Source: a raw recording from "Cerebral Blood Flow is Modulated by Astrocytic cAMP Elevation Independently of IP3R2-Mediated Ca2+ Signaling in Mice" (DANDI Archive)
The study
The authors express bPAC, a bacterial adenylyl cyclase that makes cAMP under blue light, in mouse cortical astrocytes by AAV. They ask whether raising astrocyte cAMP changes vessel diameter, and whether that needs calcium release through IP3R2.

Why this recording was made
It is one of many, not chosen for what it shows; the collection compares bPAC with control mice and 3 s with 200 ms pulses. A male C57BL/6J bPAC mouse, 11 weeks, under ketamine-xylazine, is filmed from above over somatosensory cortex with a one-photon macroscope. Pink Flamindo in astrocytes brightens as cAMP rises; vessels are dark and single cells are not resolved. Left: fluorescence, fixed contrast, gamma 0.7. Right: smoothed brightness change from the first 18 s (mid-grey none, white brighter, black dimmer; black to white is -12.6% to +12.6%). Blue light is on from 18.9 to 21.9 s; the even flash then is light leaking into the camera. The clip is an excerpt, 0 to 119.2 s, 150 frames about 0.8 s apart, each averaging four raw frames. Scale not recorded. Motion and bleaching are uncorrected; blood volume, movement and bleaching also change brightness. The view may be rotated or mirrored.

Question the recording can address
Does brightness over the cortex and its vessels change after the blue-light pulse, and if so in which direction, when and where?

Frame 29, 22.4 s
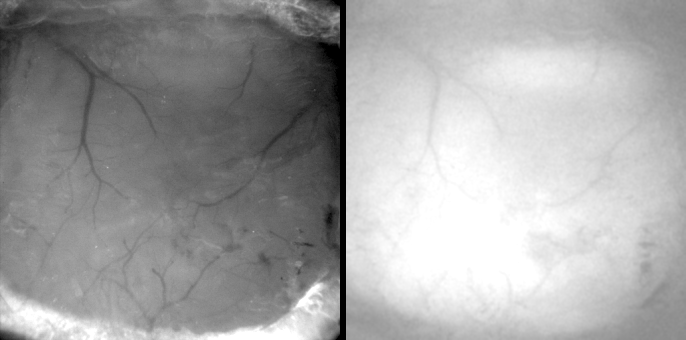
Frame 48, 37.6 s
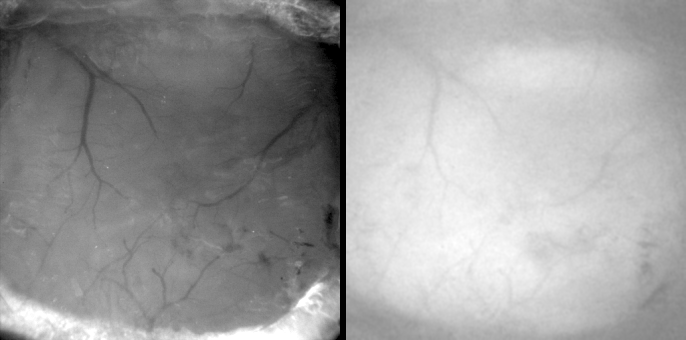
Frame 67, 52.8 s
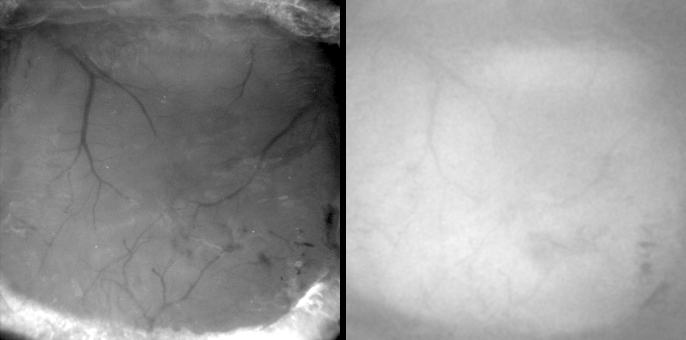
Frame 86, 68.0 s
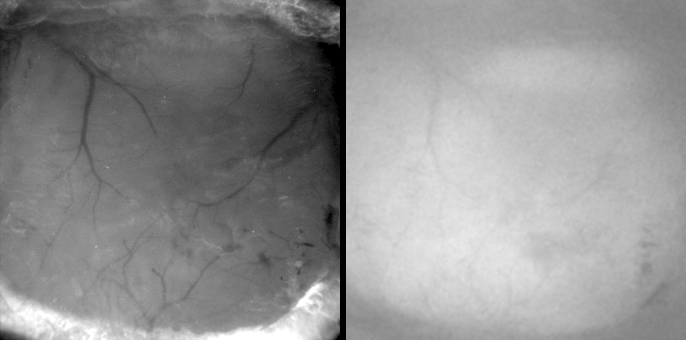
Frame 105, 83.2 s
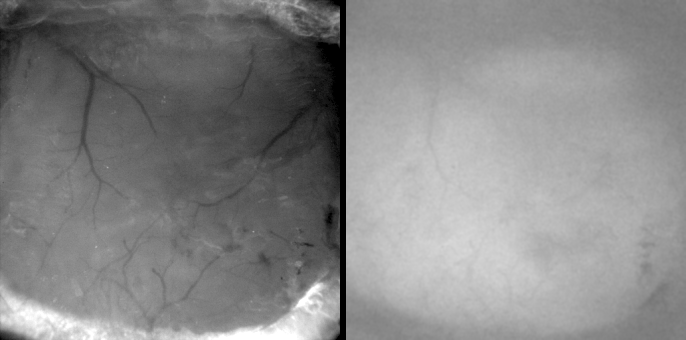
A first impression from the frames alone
A long plateau followed by a fall that steepens instead of slowing. Seen: the notes measure the cortex at about 9.8% above baseline at 22.4 s, 8.5% at 37.6 s, 7.6% at 52.8 s, 6.5% at 68.0 s, 4.8% at 83.2 s, 3.0% at 98.4 s and near 1% at 119.2 s. Established: first-order clearance read by an unsaturated sensor should slow as it nears baseline. Inference: the shape fits a near-saturated sensor, but saturated (zero-order) phosphodiesterase or slowly rising phosphodiesterase activity, for example PKA activation of PDE4, would also give a late, steep fall. PKA feedback would be a biological shut-off rather than a sensor limit.

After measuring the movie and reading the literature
More light makes astrocyte cAMP signal fade slower
In three of three mice given a 3-second blue pulse the astrocyte cAMP signal stays high and then falls faster for about a minute, and in both mice also given a 0.2-second pulse the longer pulse's signal falls about half as fast at the same brightness, so a saturated sensor plus one simple clearance rate is not enough; the cause is untested.

Blue light makes bPAC produce cAMP in astrocytes, and Pink Flamindo brightens. The reader noticed that after 3 s of light the brightness stays high and then falls ever faster.

The tests that would settle the cause could not be run: no 3 s control was available, and there are no inhibitors, depth data or second sensor. What follows is about shape.

The steepening is real in 3 of 3 bPAC mice given 3 s of light. Here the slope goes from -0.064 (26-50 s) to -0.095 (60-84 s) to -0.151 %/s (84-104 s), errors near 0.01, and mid is steeper than early in 100, 100 and 94 of 100 tiles. Motion and drift do not explain it. The one control, 200 ms, only drifts. The title goes too far: late is steeper than mid in only 66, 46 and 42 of 100 tiles, one film already slows, and after drift correction the clip ends about 3% above baseline. The excerpt cuts off the tail; both 200 ms films, which reach baseline, show normal slowing.

Near-saturation is supported: fifteen times longer light gives 1.28-1.38 times the signal. But if that hid one memoryless clearance law, the two pulses in one mouse should overlay after a time shift. In 2 of 2 mice they do not. The shift grows from 38 to 60 s and from 24 to 52 s, and at equal brightness the 3 s signal falls about half as fast, in 59 of 59 and 97 of 97 scorable tiles. Rescaling by up to 20% and three drift corrections leave a ratio of at least 1.6 wherever it could be computed.

The mechanism is inferred. In joint fits uniform linear clearance fails, with or without a light gradient. Saturable clearance with a gradient fits, but so does linear clearance with a slow cAMP pool and a gradient. Phosphodiesterase saturation is plausible from published Km values but not shown. PKA-activated PDE4 predicts the opposite dose effect; alone it fits one mouse nearly as well and the other badly, so it is disfavoured, not excluded. The macroscope sums depths, and that sum may help shape the curve. Vessel contrast changes only 1.0-1.6%.

The nearest opened paper, PMC5544736, shows that longer light gives longer Pink Flamindo responses with bPAC in HeLa cells. Left as new is the in vivo astrocyte setting and the failed overlay in two mice. The source paper could not be read, and the record is silent on decay.

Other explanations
1. Saturated sensor with simple uniform first-order clearance only. For: small amplitude gain, plateau. Against: time shift fails in 2 of 2 mice. About 5%.
2. Saturable phosphodiesterase, saturated sensor, light gradient. For: fits both doses; literature Km of PDE3/10 below 0.4 uM and PDE4 1.2-5.2 uM lies below the Pink Flamindo Kd of 7.2 uM. Against: Km not identifiable (0.15 to 50 sensor half-points fit almost equally); fit prefers cyclase shut-off near 2-3 s and worsens in 306/307 at 12-20 s (0.38-0.44), although bPAC currents half-decay in about 10 s in neurons. About 30%.
3. Linear clearance with a slow pool, saturated sensor, gradient. For: fits equally with shut-off 8-12 s. Against: pool unobserved, extra parameters. About 40%.
4. PKA-activated PDE4 shut-off. Predicts faster clearance after the larger dose, opposite to 2 of 2 mice. Alone, with gradient, it fits 0.25-0.28 in 220/221 (close to the best) but 0.61-0.71 in 306/307; added to saturable clearance it improves nothing. About 12%, not excluded.
5. Bleaching or lamp drift: drifts 0 to -0.03 %/s leave the steepening. About 2%.
6. Photoactivation of the sensor by 3 s light: untested in tissue, no 3 s control. The fast drop just after the pulse (the steepest point in all three 3 s films) could be this or pulse smoothing. Sensor-only HeLa cells showed little increase. About 6% as a contributor to the minute-scale shape.
7. Blood volume: vessel-to-neighbour ratio changes 1.0-1.6% and recovers with the signal; diffuse capillary blood was not measured. About 5%.

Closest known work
Nearest, opened: PMC5544736, Pink Flamindo with bPAC in HeLa cells; amplitude and duration depend on blue-light duration; Kd 7.2 uM; in vitro response peaks within 5 s. Same sensor, cyclase and dose-duration rule. Left as new here: living cortical astrocytes, and in 2 of 2 mice the decays at two doses not overlaying after a time shift; the passages read do not test that.
PMC8522238 (opened): longer light gives larger, longer cAMP currents in neurons; bPAC half-decay 10 s. Different cell and readout.
PMC3169605 (opened): PDE Km values and their saturation order; HEK cells, no bPAC.
PMC6981284 (opened): Pink Flamindo in mouse cortical astrocytes in vivo, driven by noradrenaline.
PMC8760681 (opened): bPAC-driven silencer, long-lasting currents, no decay analysis in the passages read. PMC4298566 (opened): no match for decay terms. PMC12554215: abstract only.

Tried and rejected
Exponential fits, to zero or a free floor: rejected for 3 of 3 3 s movies. Continued steepening to the end: not supported in 235 and 307 (42-46 of 100 tiles). Drift and amplitude rescaling as the cause of the failed shift: rejected (at scale 0.7 the 3 s trace starts near or below the 90% level, and at 1.2 with the largest drift one ratio could not be computed, so those are not used). One call crashed at its last drift setting and was replaced by a check. Depth-dependent linear clearance rate: no gain. Saturable phosphodiesterase as the unique fit: withdrawn when the slow-pool model tied. Fits are local least squares from two or three starts, several parameters at bounds; they are not measurements, and a global search might rescue a rival.
Processing: averaging four raw frames (0.8 s) and resizing cannot make a minute-long curve. The excerpt (raw frames 231-830 of 1600) does cut off the tail and so helped the 'no slowing' impression. One-photon imaging sums depths, which may itself help shape the decay; the best fits need such a gradient.

